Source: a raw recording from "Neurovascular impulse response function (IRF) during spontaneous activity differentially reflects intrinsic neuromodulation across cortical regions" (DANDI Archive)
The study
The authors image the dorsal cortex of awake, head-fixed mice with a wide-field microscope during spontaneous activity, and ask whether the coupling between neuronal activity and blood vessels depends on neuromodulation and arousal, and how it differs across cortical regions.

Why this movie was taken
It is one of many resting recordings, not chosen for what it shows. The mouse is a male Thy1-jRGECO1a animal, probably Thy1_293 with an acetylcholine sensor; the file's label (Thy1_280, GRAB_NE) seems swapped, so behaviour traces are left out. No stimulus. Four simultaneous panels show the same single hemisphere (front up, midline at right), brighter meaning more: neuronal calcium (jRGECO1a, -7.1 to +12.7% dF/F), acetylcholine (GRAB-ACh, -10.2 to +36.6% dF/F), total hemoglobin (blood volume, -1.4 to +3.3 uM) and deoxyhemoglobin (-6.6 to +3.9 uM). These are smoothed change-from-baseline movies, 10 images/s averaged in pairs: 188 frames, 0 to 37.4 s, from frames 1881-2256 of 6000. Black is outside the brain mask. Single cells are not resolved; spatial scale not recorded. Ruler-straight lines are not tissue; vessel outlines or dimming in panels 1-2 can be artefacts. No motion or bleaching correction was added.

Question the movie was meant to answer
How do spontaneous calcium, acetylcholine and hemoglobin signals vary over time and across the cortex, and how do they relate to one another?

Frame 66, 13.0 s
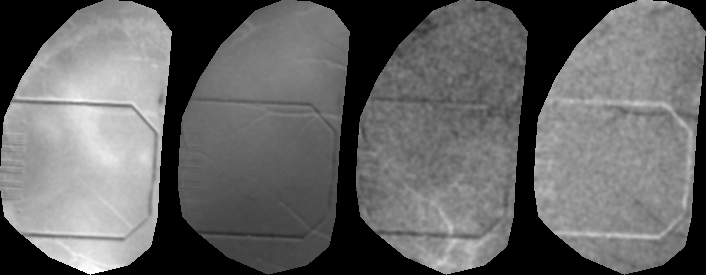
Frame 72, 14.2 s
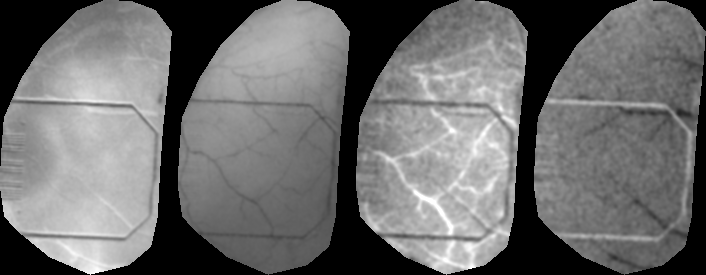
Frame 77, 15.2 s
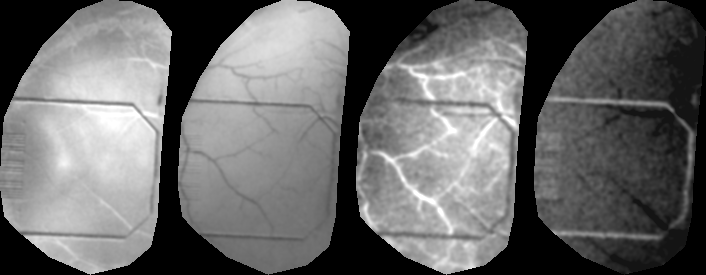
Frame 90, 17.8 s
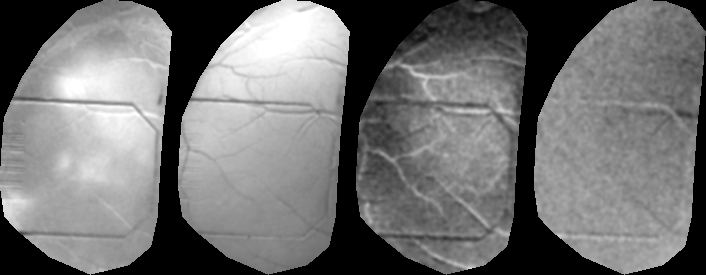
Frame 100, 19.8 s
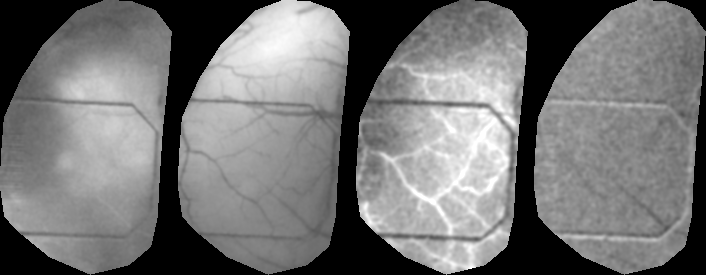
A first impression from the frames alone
The two sensors carry different residual blood: calcium mirrors deoxyhemoglobin in veins, acetylcholine mirrors volume in arteries. Seen: at 14.2-14.8 s the filled arteries are dark branches in the acetylcholine panel and nearly absent from the calcium panel. In calcium, the oblique posterior vein is a bright line when its deoxyhemoglobin is low (13.0-16.0 s) and dark when it is high (24.4, 30.8, 35.2 s); the transverse vein is dark at 24.4 s. A branching arc along the anterior frontal edge is bright at 7.4-8.4 and 22.8 s and dark at 3.2, 29.8-30.8 and 34.0 s, roughly inverse to deoxyhemoglobin. Established: deoxyhemoglobin absorbs red emission more than oxyhemoglobin does, while both absorb green. Inference: residual contamination is sensor-specific. The low calcium at 24.4 s would then be biased mainly by high deoxyhemoglobin rather than by returning blood, and the anterior-edge dip read as neuronal at 2.8-3.2 s may be largely a vessel.

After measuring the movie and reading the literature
Leftover blood shadows, but not fixed by sensor
In one mouse the calcium picture keeps a faint imprint of oxygen-poor blood in veins and the acetylcholine picture an imprint of swelling arteries, but in two other mice the acetylcholine picture follows oxygen-poor venous blood instead, so the split looks like an imaging artefact that changes between animals or sessions, not a fixed property of the two sensors.

The tests that would settle the cause, uncorrected movies and inert fluorophores, are not available, and the dataset paper's Methods could not be found. What follows is correlation in processed movies.

Surface vessels lie between cortex and camera, so their blood can imprint on fluorescence. The first reader proposed a sensor-specific imprint: calcium mirrors deoxyhemoglobin in veins, acetylcholine mirrors volume in arteries.

In this movie most of the description holds. Oblique-vein contrast in calcium follows deoxyhemoglobin inversely (r=-0.88, largest shifted null 0.46; partial -0.73 given surrounding calcium, which it also follows at 0.89). The transverse vein behaves likewise but is also dark in acetylcholine and lies beside a seam. Arteries in acetylcholine follow total hemoglobin (-0.93) and darken 3.3% at 14.8 s against 0.5% in calcium. Part of that is not volume: at 22.8 s arterial volume contrast is gone, yet acetylcholine arteries are 0.9% dark, as if vessel pixels simply hold less sensor (inference).

The anterior arc fails: its contrast follows surrounding calcium (0.90), and against local deoxyhemoglobin the sign is wrong (+0.48). Calling the 3.2 s dip a vessel is unsupported, though a contribution is not excluded.

The sensor rule fails outside this mouse. Arterial acetylcholine follows volume in 18 of 19 pieces from this mouse's two movies but 3 of 30 from three movies of two others. In those two mice acetylcholine follows deoxyhemoglobin in 8 of 8 vein segments, five distinct veins (-0.72 to -0.98), more steeply than calcium (visible). Calcium keeps a negative deoxyhemoglobin term in 14 of 14 segments given surrounding calcium, but one raw correlation is positive, and impure automatic masks pass r<-0.5 in only 5 of 23 pieces there. So the calcium half repeats, weakly, in three mice; the acetylcholine half is peculiar to one mouse or session.

Could preparation produce this? The panels are processed dF/F and computed hemoglobin, so the authors' correction is the leading suspect. The excerpt makers' smoothing, pair averaging and linear scaling should not create opposite vessel patterns (inference), but 37 s windows holding one large arousal-like event share slow trends; hence the drift-removed (-0.82, -0.90) and shifted controls. Motion was not measured.

The likely cause is mundane: the apparent instrument paper corrects green only (PMC11177117), so calcium may be uncorrected and acetylcholine may carry a correction remainder (inference). That jRGECO1a needs its own two-wavelength correction is published (PMC10592480), as are residual vessel artefacts (PMC5003860). New is only the between-mouse difference, in three mice. Whether low calcium at 24.4 s is biased cannot be told.

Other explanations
1. Fixed, fluorophore-specific residuals (first reader). For: both movies of this mouse. Against: 8 of 8 ACh vein segments in two other mice follow HbR; ACh arterial-volume residual in only 3 of 30 pieces there. About 5% as a general rule. Its weaker half, that calcium over veins carries some HbR residual, about 75%, lowered because automatic masks exceed r<-0.5 in few pieces of other mice.
2. Signal dilution (vessel pixels hold less sensor and change less). For: ACh arteries stay dark at 22.8 s after volume falls; local-ACh beta -0.43 beside HbO -0.82; in rec_16123989 calcium over a vein is dark when active cortex is bright. Against as sole cause: ACh-HbT partial -0.89; the main vein is brighter, not dimmer, when calcium is high. Contributory about 80%, sole about 5%.
3. A multiplicative gain on calcium at the vein. For: contrast follows surrounding calcium at 0.89. Against: partial with HbR -0.73. About 10%.
4. Real perivascular signal. Against: sharp vessel shape; vessel-level lag was not tested. About 3%.
5. Motion or seam. Frame motion was not measured. The transverse vein beside a seam is suspect; the oblique vein and artery masks exclude seams. About 7%.
6. Noise shared through the correction. Not tested; over-correction for HbR would give the opposite, positive, sign for calcium. About 5%.

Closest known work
Nearest: PMC10592480 (opened): Thy1-jRGECO1a, 565 nm excitation and ~630 nm emission, both attenuated by hemoglobin and needing a two-wavelength correction, judged by removal of vessel-like artefacts, and different from GCaMP's. Same principle; no GRAB sensor.
PMC11177117 (opened): same sensor pair and colours, green-only correction, 3-9% jRGECO1a crosstalk into the 470 nm channel; no vessel-wise residual comparison in the passages read.
PMC5003860 (opened): arterioles change volume with little HbR, veins mainly HbR; minor vessel artefacts remain after correction with estimated pathlengths. GCaMP only.
PMC12119086 (opened in part): surface-vessel volume and oxygenation occlude green fluorescence.
Left as new: only the between-mouse difference in the ACh residual (3 mice), a technical detail of this dataset.

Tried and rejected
First vein mask was empty and the script failed; remade in a check. First arc mask covered the whole front (2,604 px); replaced by a line mask (424 px). Automatic masks mix veins with seam remnants and side lobes, and their counts are lower than the per-vessel results; both are reported.
Went against my reading: calcium-HbR over one vein is +0.21 in rec_16123989 and only -0.15 in rec_16123988, the same vein; ACh in rec_16124007 veins also has negative HbR partials (-0.32 to -0.60), so ACh in this mouse is not purely volume-like; arterial ACh in the other mice has some HbR relation (-0.41 to -0.43); calcium over main arteries follows HbR at -0.60 in frames 1-65.
Global calcium-HbR lag: broad trough, about -0.55 to -0.63 from -0.4 to +1.0 s; it cannot separate contamination from neurovascular coupling.
Not established: that low calcium at 24.4 s is mainly HbR bias. Global HbR rises about 3.7 uM from 22.8 s while calcium falls about 3.5%; the vein slope (-0.88 %/uM) would give that size but need not hold in tissue.
Not run: motion tracking, vessel-level lag, uncorrected data, inert fluorophores.

